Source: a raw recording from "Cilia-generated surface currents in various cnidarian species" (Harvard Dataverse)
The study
The authors filmed live cnidarians from many groups (including corals, anemones, corallimorpharians, octocorals and jellyfish) after applying fluorescent beads, to trace any water movement along the body surface. There are usually three specimens or colonies per species; no treatments or controls are recorded.

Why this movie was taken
It is one recording in this cross-species survey. It shows live Ricordea sp., specimen #3, a corallimorpharian: a flat polyp whose oral disc bears short berry-like tentacles (general knowledge). A concentrated suspension of 63-75 µm beads was applied at an unrecorded time. Colour-camera view under red fluorescence lighting (bead size and lighting inferred from the same-named video). Beads are bright dots, clumps or defocused discs; tissue tints depend on the lighting. Cilia are not labelled. Orientation is unknown, and other objects may be substrate, dish or tools; a round black border is the edge of the optics. About 16 µm/pixel (inferred); 258 consecutive frames, 0.0667 s apart, 0 to 17.1 s at the listed 15 frames/s (unverified). Beads can also move by sinking, leftover flow or animal movement, or stick in mucus; whole-view shifts and focus or brightness changes can come from the camera or operator.

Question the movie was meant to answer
Do beads move along the surface of this animal and, if so, where, in what direction and how fast?

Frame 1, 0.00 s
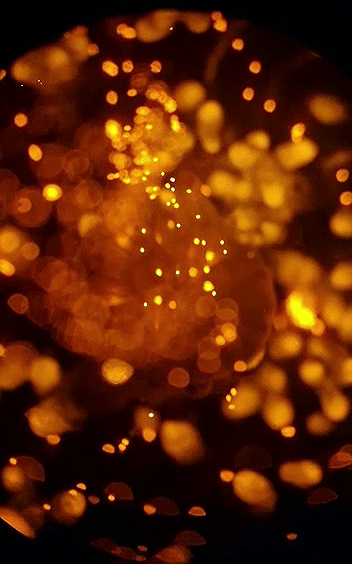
Ricordea is a flat polyp, and its oral disc is a living sheet: an outer epidermis and an inner gastrodermis separated by mesoglea, usually with symbiotic algae in the gastrodermis. Short, rounded tentacles cover the disc around a mouth that opens into the gut. In corals and anemones, epidermal cells commonly carry beating cilia and gland cells secrete mucus; together they can carry particles toward the mouth for feeding or off the edge for cleaning, and surface flow also thins the stagnant layer that limits gas exchange. The beads test whether this polyp drives such transport, and along what route.

Here the polyp appears expanded, with plump, separate tentacles surrounding a broad, smooth, translucent swelling that is probably the raised tissue around the mouth, although no opening can be identified. The beads are unevenly distributed: a dense patch lies over one flank of the swelling, sharp single beads are scattered across it, and a few lie on or beside tentacles. Beads at many focal depths suggest that some are still suspended or resting at different heights. The patch could mark mucus trapping, converging flow or simply where the suspension landed; a single frame cannot separate these or show that cilia are active.

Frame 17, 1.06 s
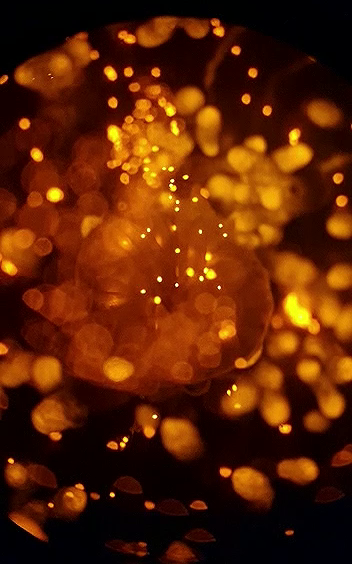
Water or mucus is now moving along the swelling in two directions at once. Several small, sharp beads go toward the flank where the dense patch lies, those near the midline in a narrow file, covering roughly 0.2-0.35 mm in about a second. Another bead runs the opposite way, from the patch side toward the swelling's centre, covering nearly 0.5 mm with a peak near 0.8 mm/s before it slows beside beads resting on a fold. A whole-view shift cannot explain opposite paths, and some larger beads stay almost still.

Such speeds fit the surface currents that beating epidermal cilia drive in other anthozoans, so a ciliary component is probable; the fast inward run is the stronger hint, because it opposes the general drift. Leftover flow or a sloping surface could still supply the slower outward stream. One more bead first slips inward and then turns back outward, as if it crossed between layers. The stationary beads probably rest in slower water or stick in mucus.

The swelling looks clearer while the whole view shrinks by about 2%, so refocusing explains that clarity. The blurred edge opposite the patch is made of overlapping defocused beads, so it does not show tissue inflating.

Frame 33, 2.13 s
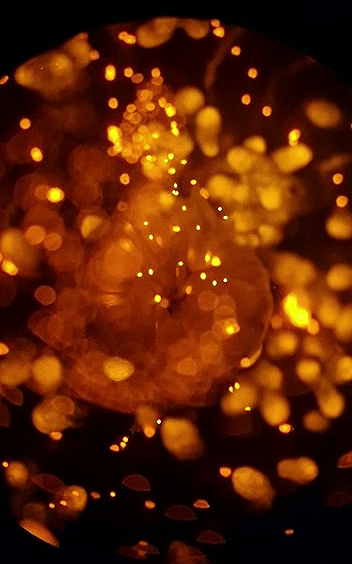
The surface transport is not one uniform stream, and the mouth now shows itself. A dark gape roughly 0.4-0.5 mm across appears at the swelling's centre with folds converging on it. Part of that clarity comes from blurred beads sliding off it, so active opening is not proven. A larger bead that had rested on a fold shifts about 0.3 mm to the edge of the gape, stretching and dimming as it goes. It may be sinking in or sliding behind translucent lip tissue; swallowing is not shown. At the end a faint, blurred bead appears inside the opposite edge of the gape, beside a bead resting on the lip, so something may also be rising out.

Several small beads still travel toward the patch at 0.2-0.3 mm/s, but one stops partway and turns back, and another runs toward the lip and then turns away. Ciliary currents at different heights remain plausible.

The blurred margin opposite the patch advances about 0.3 mm while the polyp's sharp rim and the tentacles hold still. That margin is a sheet of defocused beads, probably floating above the polyp and drifting away from the patch, so water at that height moves against the outward stream over the oral tissue.

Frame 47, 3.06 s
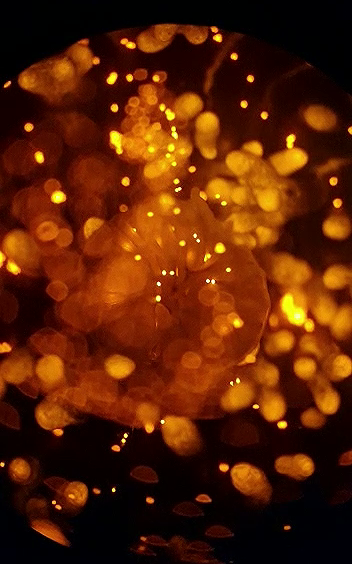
The mouth now passes particles both ways, and its gape narrows to a small slit as folds and a pointed flap come across it. The larger bead at its edge stretches, fades to a sliver and is nearly lost among the folds while nearby beads stay sharp. Lips closing over it would fit ingestion, but sliding behind a lip would look the same. On the opposite edge, the faint bead that had just appeared sharpens almost in place and then leaves toward the patch, averaging about 0.55 mm/s with a peak near 0.9. In black corals, particles are carried to the mouth and occasionally ejected from it (PMC13319206), so such release is not unusual for a hexacoral polyp.

Inward transport is strong too. Two beads from the patch side run toward the mouth with peaks of 0.8-0.9 mm/s, and a third slips inward and stalls beside the stationary lip bead, while others go outward at 0.2-0.35 mm/s. Opposing ciliary layers would explain this, though moving lips must stir the water as well.

Refocusing shrinks the view by about 2% and sharpens the folds. The polyp's sharp rim does not move; the blurred edge that advances another 0.2-0.3 mm is the drifting sheet of defocused beads.

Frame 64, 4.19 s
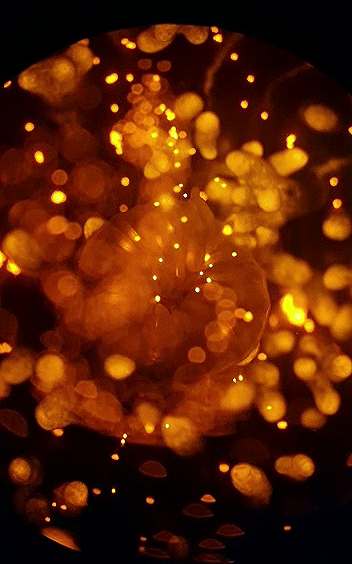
The tissue around the mouth carries inward and outward traffic side by side, with the inward lane the faster. Two small beads run from the patch side toward the mouth. The faster covers about 0.6 mm, peaking near 1 mm/s in the first half-second, then brakes and turns sideways beside the opening. Close by, other beads travel toward the patch at only 0.2-0.4 mm/s, while the larger bead on the lip stays put. One bead reverses twice between them, and the pair that had converged separates. Near the patch-side rim, a bead that had been travelling outward has turned and begins to creep back inward. This pattern fits a fast inward layer beneath or beside a slower outward one, with water turning over where they meet; cilia are the probable drive, though moving lips could also stir the water. The sliver of the bead at the mouth's edge is now lost from view, and swallowing remains unproven.

Moderately defocused beads far apart share a slower drift of about 0.2 mm/s, so some background flow persists but cannot explain the opposing paths.

The sharp rim holds still while radial folds stay clear. The blurred edge opposite the patch advances about 0.25 mm, which is the sheet of defocused beads drifting and not the oral tissue.

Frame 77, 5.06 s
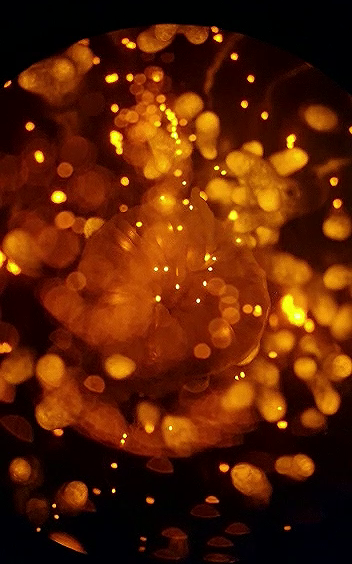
The mouth releases another particle. A bead appears faint and blurred beside the larger stationary lip bead, sharpens while almost in place, then moves nearly 0.3 mm toward the patch in about a quarter-second, near 1 mm/s. It comes out at the same corner of the mouth as the bead that rose there about 2.5 s earlier, so this looks like a repeated outflow from the gullet or an upward ciliary current at the lip. The bead that vanished on the other side of the mouth need not have been retained; whether this is the same bead is unknown.

Opposing traffic persists around it. From the patch side, a bead advances toward the mouth at about 0.25-0.3 mm/s, while others travel outward at 0.2-0.35 mm/s. Two pairs also close from opposite directions, and one pair passes and separates. This supports layered currents or small eddies, probably ciliary, over a uniform slide down the surface.

The polyp's rim and nearby tentacles hold still. Blurred beads keep drifting in two directions, moderately defocused ones toward the patch and the most defocused sheet away from it, so background flow remains and differs with height.

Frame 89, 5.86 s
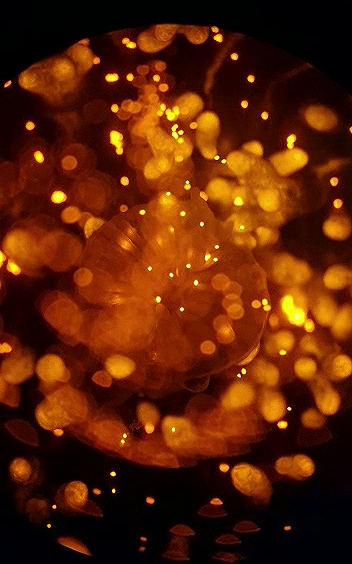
Beads keep shuttling both ways between the mouth and the patch, so the oral surface is recirculating particles rather than clearing them. From near the patch-side rim, one bead comes inward and speeds up to about 0.45 mm/s while its neighbours go outward at 0.2-0.3 mm/s. Beside the mouth, the bead just released continues toward the patch at nearly 0.5 mm/s and passes one moving slowly inward at about 0.2 mm/s. Such close shear fits ciliary currents at different heights, though moving folds could also stir the water.

A small bead also crosses the mouth region sideways, peaking near 0.6 mm/s, then slows to less than half that over the centre, while the larger bead at the lip stays put. It probably enters slower water; it stays sharp, so no ingestion is seen.

Drifting blurred beads now increasingly veil the mouth, so whether it is open cannot be judged. The blurred edge opposite the patch advances only about 0.15 mm while the sharp rim stays in place, again because the sheet of suspended beads moves, and it is slowing.

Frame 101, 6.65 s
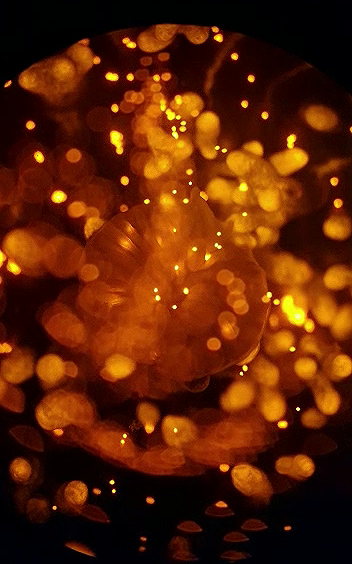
Beads now gather around the mouth from several sides, the clearest sign so far that particles reach it and linger. One bead runs toward the lip, peaking near 0.7 mm/s, then brakes sharply as it draws up beside the stationary lip bead. Another closes from the opposite side at about 0.3 mm/s, and the bead that had crossed the centre slows almost to a stop. All stay sharp, so none is seen being swallowed. Slow water where currents meet or turn could hold them; mucus at the lip is another possibility.

Farther out, a bead that had travelled outward to near the rim and turned there now speeds inward, peaking near 0.75 mm/s, and passes an outgoing pair beside the central fold. One bead tracing both directions links the two streams into a single overturning circuit, which fits a ciliary vortex better than two unrelated flows. The outward stream itself continues at 0.15-0.35 mm/s.

The polyp's rim holds still, while the blurred sheet beyond it advances a little over 0.1 mm and other defocused beads drift the other way.

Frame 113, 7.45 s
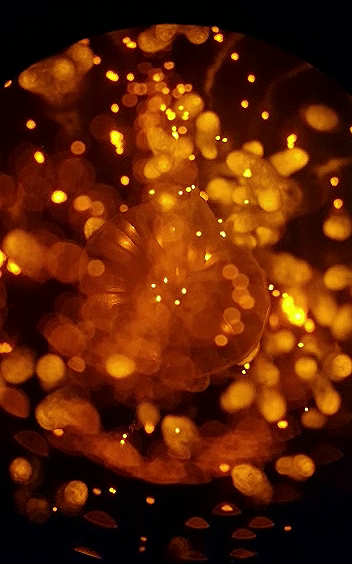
The mouth region now holds particles without capturing them all, as expected where currents slow and turn. One bead covers about 0.2 mm toward the lip in its first 0.4 s, peaking near 0.6 mm/s, then brakes and joins the slow beads over the centre. These beads shift only slightly against one another and stay sharp, so ingestion is not seen. Meanwhile a bead beside the central fold leaves steadily toward the patch at about 0.3 mm/s, and others near the flanking tentacles keep pace at 0.25-0.3 mm/s. Water a few tenths of a millimetre from the lip therefore keeps flowing outward while the beads at the lip linger.

Near the patch-side rim, three separated beads draw into a short row, one still going outward and two slowing and edging inward. This is where the outward stream slackens and some beads turn back. Ciliary recirculation remains probable.

Most defocused beads across the polyp share a shift of 0.1-0.2 mm toward the patch, while the most blurred sheet moves a similar distance away from it. The sharp rim does not move.

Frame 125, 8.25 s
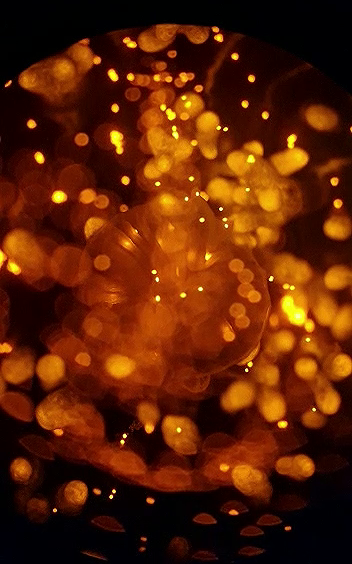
The loose group near the mouth now breaks up, so particles pause around it without being committed to capture. The stationary lip bead does not move and another bead creeps about 0.15 mm. A third speeds up gently and leaves sideways at roughly 0.35 mm/s. The remaining two converge until they nearly touch, then separate; their identities are uncertain at closest approach, but one continues toward the patch while the other turns back. All stay sharp, with no visible ingestion. Slow, curving water between currents explains this better than firm mucus binding.

At the patch-side rim, the short row opens again: its middle bead goes outward nearly 0.2 mm while its neighbours move inward about 0.13 mm. That fits shear between layers at the place where outgoing beads turn back, probably cilia-driven. Farther along the flank, three beads keep pace toward the patch at 0.25-0.3 mm/s, showing a coherent outward stream.

Defocused beads still drift together at 0.15-0.2 mm/s while beads on tentacles hold nearly still, so background flow also persists.

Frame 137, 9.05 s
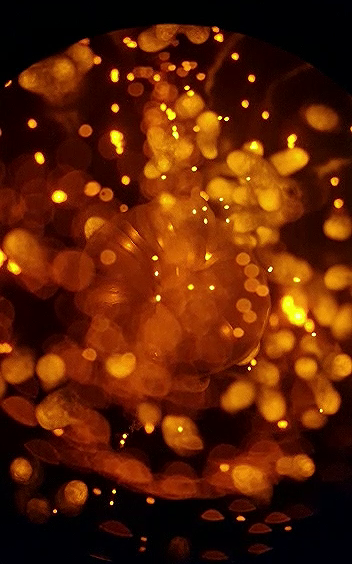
The outward stream is now draining beads from beside the probable mouth. Of the pair that nearly touched near the lip, the leader keeps moving toward the patch at about 0.3 mm/s. The other, which had turned back, pauses and makes a small outward hop, staying within 0.5 mm of the lip. The other two of the group glide sideways toward the flank at roughly 0.2 mm/s, and the stationary lip bead holds. Once more, slow water fits better than capture, and no ingestion is visible.

Near the patch-side rim, the two beads that had edged inward now speed up: one covers nearly 0.5 mm toward the central fold, peaking around 0.8 mm/s, and the other follows at 0.3 mm/s. Neighbours on the flank go outward at only 0.2-0.3 mm/s. Between these streams, an inward and an outward bead nearly touch, then separate; they probably pass at different heights, though identities blur there. Beads that slow at the rim and then accelerate inward fit water sinking into a fast ciliary layer near the tissue.

Defocused beads again shift together by 0.1-0.2 mm while the sharp rim holds still.

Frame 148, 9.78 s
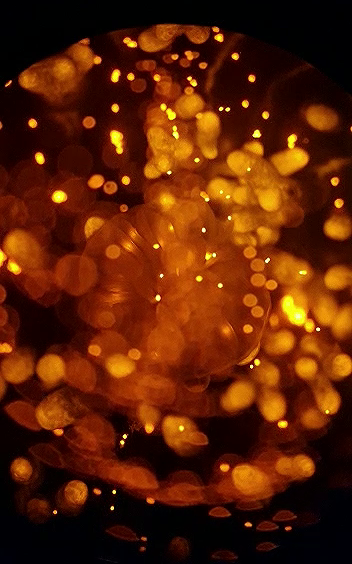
Fast inward transport is the main event: a bead from the patch-side rim runs about 0.6 mm in 0.7 s to the central fold, peaking near 1.1 mm/s, dims briefly as it reaches the fold, then reappears and slows beside the bead settled there. A second bead follows at about 0.45 mm/s. Neighbours go outward at 0.15-0.25 mm/s and the fold stays put, so neither drift nor tissue movement explains the run. The brief dimming suggests it travels low, in a probably ciliary layer close to the tissue.

Over the mouth, flow still turns beads around rather than capturing them. The lead bead continues toward the patch at 0.25 mm/s, but its follower slips back about 0.15 mm toward the lip, pauses, then curves outward again, as in a small eddy. The other two glide toward the flank at 0.2-0.25 mm/s.

The outward stream is not confined to oral tissue. Free beads above tentacles on the patch side move the same way at about 0.2 mm/s, so background flow could supply much of it there. Beyond the opposite rim, however, a few sharp beads creep away from the polyp in other directions, so the drift is not one uniform current.

A blurred, lens-shaped outline slides past a tentacle; it matches nearby defocused beads and is probably a bead.

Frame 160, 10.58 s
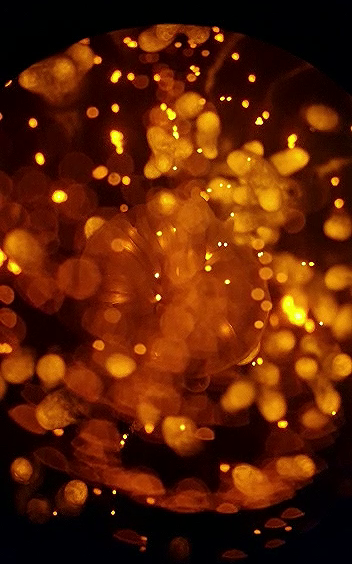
The water above the oral surface is still layered, and an inward bead now slows and turns where it meets an outgoing one. The inward bead runs from the patch side, peaking near 0.8 mm/s, then slows to about 0.4 mm/s and turns sideways near the central fold. It comes level with the earlier inward runner, which has turned at the fold and is now heading back outward at about 0.3 mm/s; they end only 0.1 mm apart. Both beads therefore trace the same hairpin: fast inward to the fold, then slowly outward. Such inward travel against its neighbours is probably cilia-driven, with braking where the bead leaves that layer.

The outward stream says less about cilia. Two sharp beads beyond the mouth move at 0.15-0.3 mm/s in much the same direction as moderately defocused beads over the swelling and beyond it. The largest blurred discs shift differently, so the drift varies with depth. The bead looping near the lip makes little net progress, the lip bead holds, and no ingestion is visible.

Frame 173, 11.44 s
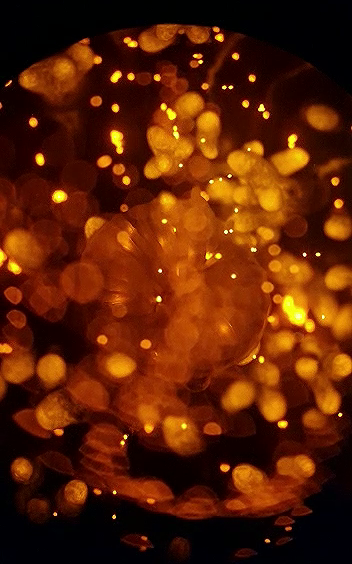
Water beside the probable mouth is still looping, and one bead makes a complete turn there. The sharp bead nearest the stationary lip bead first slips about 0.1 mm toward it in 0.3 s, then reverses and travels outward about 0.15 mm by the end. The lip bead and the highlights on the surrounding folds barely shift, so this turn is hard to blame on moving tissue or a whole-view shift. A small eddy fits better. The excursion, 0.2-0.3 mm, is similar to ciliary vortices 0.2-0.5 mm across measured over the coral Porites, which disappear when cilia are arrested (PMC7200650), but the cause here is not tested. No ingestion is visible.

Nearer the flank, the two beads that turned at the fold travel outward together at about 0.25 mm/s. Free beads over tentacles on that side move in much the same direction at similar speed, so this says little about cilia. One sharp bead near the flanking tentacles instead creeps sideways toward the oral tissue at 0.1-0.2 mm/s. It shows that layered flow persists, although the fast inward runs are not repeated here.

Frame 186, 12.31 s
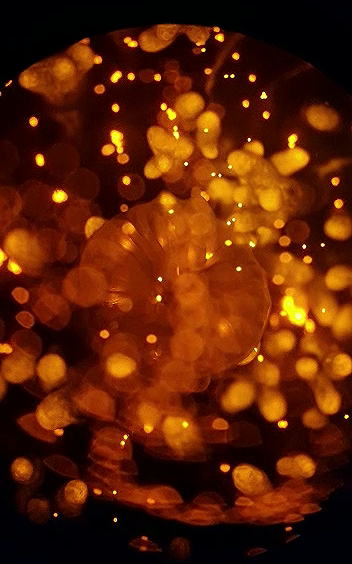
Water beside the probable mouth is still oscillating rather than flushing beads away. The bead that had looped outward near the stationary lip bead slips back about 0.2 mm toward it over roughly half a second, then turns and starts out again, ending about 0.3 mm away. This repeats the turn it made just over a second before, so the eddy is a standing feature and not a single disturbance. The bead stays sharp and separate, so neither capture nor sticking is seen; the eddy is perhaps fed by cilia.

Past a fold close by, one bead moves on toward the flank at about 0.3 mm/s while the bead on the fold edge stays, probably settled or held in mucus. Other beads over the swelling go much the same way at 0.15-0.2 mm/s, as do moderately defocused beads, so background flow can explain much of this transport.

The sharp oral rim and nearby tentacles barely shift, whereas overlapping lens-shaped outlines beyond them slide 0.1-0.2 mm. These are defocused beads, so the oral tissue itself is holding its shape.

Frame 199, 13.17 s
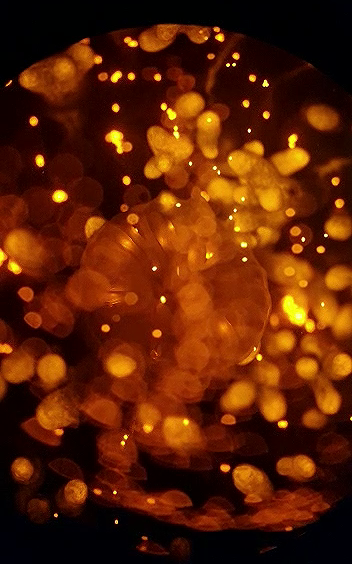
Water beside the probable mouth is still turning, and the long-stationary lip bead now begins to move. It holds for about half a second, then creeps less than 0.1 mm sideways while nearby folds and highlights stay put. It had therefore probably been resting in slow water or weakly held by mucus, not firmly attached.

The looping bead leaves the lip at about 0.3 mm/s, slows, then turns sideways, opposite to the lip bead's creep. Their gap widens from 0.3 to 0.5 mm, and both stay sharp, so there is no sign of ingestion. Opposite motion so close together fits a small eddy, possibly cilia-fed; a subtle lip movement might have freed the resting bead.

Other beads over the oral tissue move outward at 0.15-0.3 mm/s, much like free beads beyond the tentacles, so background flow again suffices. Near the flanking tentacles, one bead creeps inward against them at about 0.15 mm/s, so layered flow persists.

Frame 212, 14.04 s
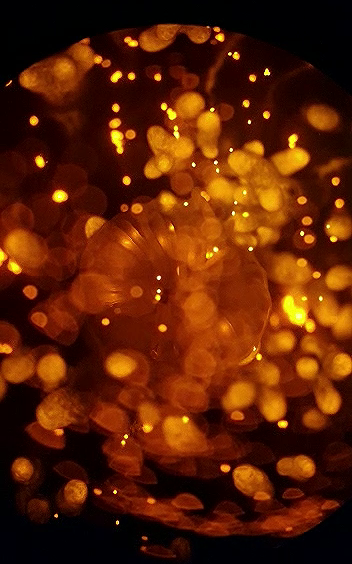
Fast inward transport across the oral tissue returns. From the flank, one sharp bead starts at about 0.4 mm/s, then accelerates to nearly 0.9 mm/s, covering about 0.5 mm toward the central folds and ending about 0.15 mm from the bead resting at the fold edge. Its former neighbour goes outward at roughly 0.3 mm/s, as do free beads elsewhere on that side, so background drift cannot drive this run. A ciliary layer close to the surface is the likeliest engine, though cilia remain unseen.

At the probable mouth, the looping bead returns about 0.2 mm toward the lip in half a second, pauses, then backs off slightly. What had looked like a single lip bead resolves into two: one rises toward the looping bead while the other shifts only slightly sideways. All three line up within about 0.3 mm and stay sharp, so they are gathering in slow, turning water without visible ingestion. The rim and larger folds hold still.

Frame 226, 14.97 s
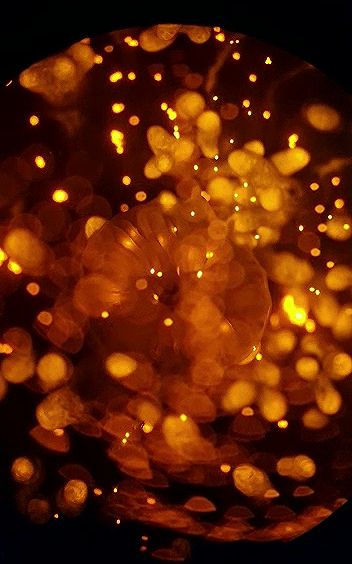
The mouth is coming into view again and probably widening. Over this second a dark gape grows beside the lip beads, while the lip tissue around it keeps the same brightness; blurred beads leaving the view above it may account for part of the change.

Water crossing the oral tissue carries the inward bead past the fold where it might have lodged. It passes close beside the settled bead at about 0.4 mm/s, then covers nearly 0.3 mm toward the mouth in the last half-second, peaking near 0.8 mm/s. The settled bead scarcely moves while free beads nearby go outward at 0.2-0.3 mm/s, so a fast, probably ciliary layer close to the tissue fits better than fold movement or drift.

Beside the mouth, the gathering of three was brief. The middle bead moves steadily outward at about 0.3 mm/s; the leader advances about 0.2 mm, then turns sideways and back, letting the follower close to 0.15 mm. The third bead stays at the lip. Near the patch-side rim another bead, apparently one that left the lip about six seconds ago, has turned and comes inward at 0.2 mm/s. Particles are therefore being returned to the mouth after leaving it.

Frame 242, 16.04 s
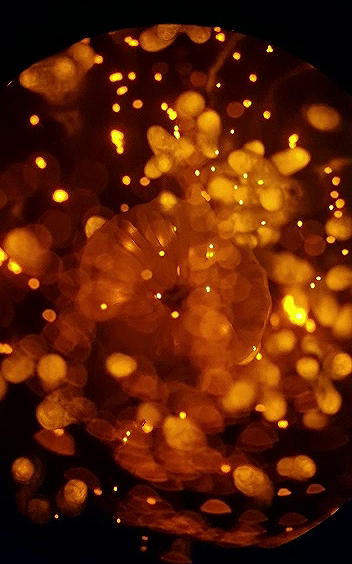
The mouth now stands open, a dark gape about 0.45 mm across, and the water beside it splits neighbouring beads between inward and outward paths. Of the close pair at the lip, one bead leaves toward the patch at about 0.3 mm/s. The other runs toward the lip, peaking near 0.7 mm/s, then slows sharply and draws up against the bead resting at the gape's edge. It stays visible, so delivery to the lip is shown but ingestion is not; slow water or lip mucus could hold both.

Across the oral tissue, the earlier inward runner slows and bends sideways away from the mouth at 0.25-0.3 mm/s, so the fast layer does not deliver every bead to the mouth. A second bead follows from the patch-side rim, covering about 0.6 mm and speeding up to roughly 0.7 mm/s as it nears the settled fold bead. Repeated runs along this path favour a persistent, probably ciliary inward route. The settled bead and the outer rim barely move, while defocused beads share a different drift of about 0.2 mm.

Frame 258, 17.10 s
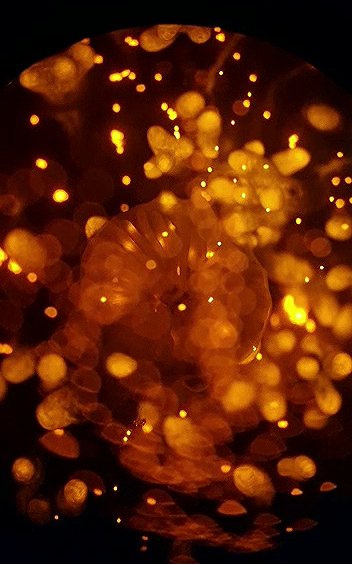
The mouth now shows its clearest sign of taking particles in. The close pair at the lip slips about 0.2 mm along the edge of the gape, dims over roughly half a second and is reduced to a barely visible speck by the end. During the same half-second a lip edge emerges beside them and the gape changes shape and narrows, so the lips are moving. A larger bead only about 0.5 mm away stays sharp and drifts outward at about 0.15 mm/s, so refocusing does not explain the loss. The beads disappear at the margin and not over the dark centre, which fits a lip fold sliding over them or lip cilia drawing them under it; swallowing is not proven.

Around the mouth, flow remains split. The bead that left outward continues at about 0.3 mm/s, close to background drift, while the inward runner that bent aside slows to under 0.2 mm/s. The second inward runner curves round the fold bead, and one bead then leaves outward about 0.1 mm, though identities blur on contact. The inward route is therefore probably ciliary but leaky, delivering only some particles to the mouth.

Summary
Ricordea's oral disc is a living epithelial sheet. In related polyps, epidermal cilia and mucus move particles across it for feeding or cleaning. Here folds surround a mouth, and beads move in layers above them. From the first second, many beads went outward, toward the initial dense patch, at about 0.2-0.3 mm/s, while others ran inward in faster bursts. Such runs, peaking at 0.7-1.1 mm/s, recurred near 0-1, 2.5-3.5, 6, 9-10.5 and 13.5-16 s. At least three beads went outward, slowed near the patch-side rim, turned and came back, so the two streams form one overturning circuit. Beside the lip one bead looped repeatedly over 0.2-0.3 mm. The mouth gape was visible near 2 s, narrowed to a slit by about 3 s, was then veiled by drifting beads, and stood open again from about 15 s. Beads came out of it near 2-2.5 s and 4.7-5 s; one was lost at its edge near 3-4 s, and two faded at the lip at 16.4-17.1 s.

The patch largely dispersed by 12.3 s, exposing tentacles, so it was mostly loose or suspended beads rather than a mucus-bound destination. The oral tissue did not inflate: its sharp rim stayed in place, and the advancing blurred edge was a sheet of defocused beads, which slowed from about 0.3 to below 0.1 mm/s.

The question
The movie answers partly. Beads do move over the oral tissue. Outward travel at about 0.2-0.3 mm/s runs throughout. Free beads beyond the polyp on the patch side match it, so background flow may explain much of it; in another take of what appears to be the same polyp the outward stream points another way. Beyond the opposite rim, though, several sharp beads move away from the polyp in other directions, so one uniform current does not describe the field. Inward travel toward the central fold and mouth is better evidence for animal-driven transport: it is two to four times faster, opposes the local drift and repeats along similar paths while the fold stays still. Beads on tentacles mostly stay put. Bead height is unknown, cilia are unseen, and there is no dead-animal or no-animal control, so ciliary surface transport is probable but unproven. Speeds rely on inferred scale and unverified timing.

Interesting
The mouth may both take in and release particles, and its lips move as it does so: the gape narrowed as one bead disappeared, and a lip edge appeared as two faded. In black corals, ciliary flow carries particles to the mouth and occasionally ejects them (PMC13319206). Loss from view is clear; ingestion is low to moderate confidence. Side-view imaging and beads with and without food extract would test it.

The circuit of fast inward and slow outward flow could give the epithelium repeated chances to sample each particle. Black corals and other hexacorals show ciliary vortices that rise toward the mouth and spread to the tentacles (PMC13319206), and Porites vortices of 0.2-0.5 mm vanish when cilia are arrested (PMC7200650). The small loop at the lip is of that size; the wider circuit is larger. Its function is a guess. Three-dimensional tracking before and after reversibly stopping cilia would show whether cilia power it.

The most defocused beads drift roughly opposite to moderately defocused ones, and their slowing suggests leftover flow dying away after the beads were added, though a return flow driven by the polyp is possible. Confidence is low. Flow mapping over live polyps, inert models and an empty dish, with oxygen profiles, would separate these.

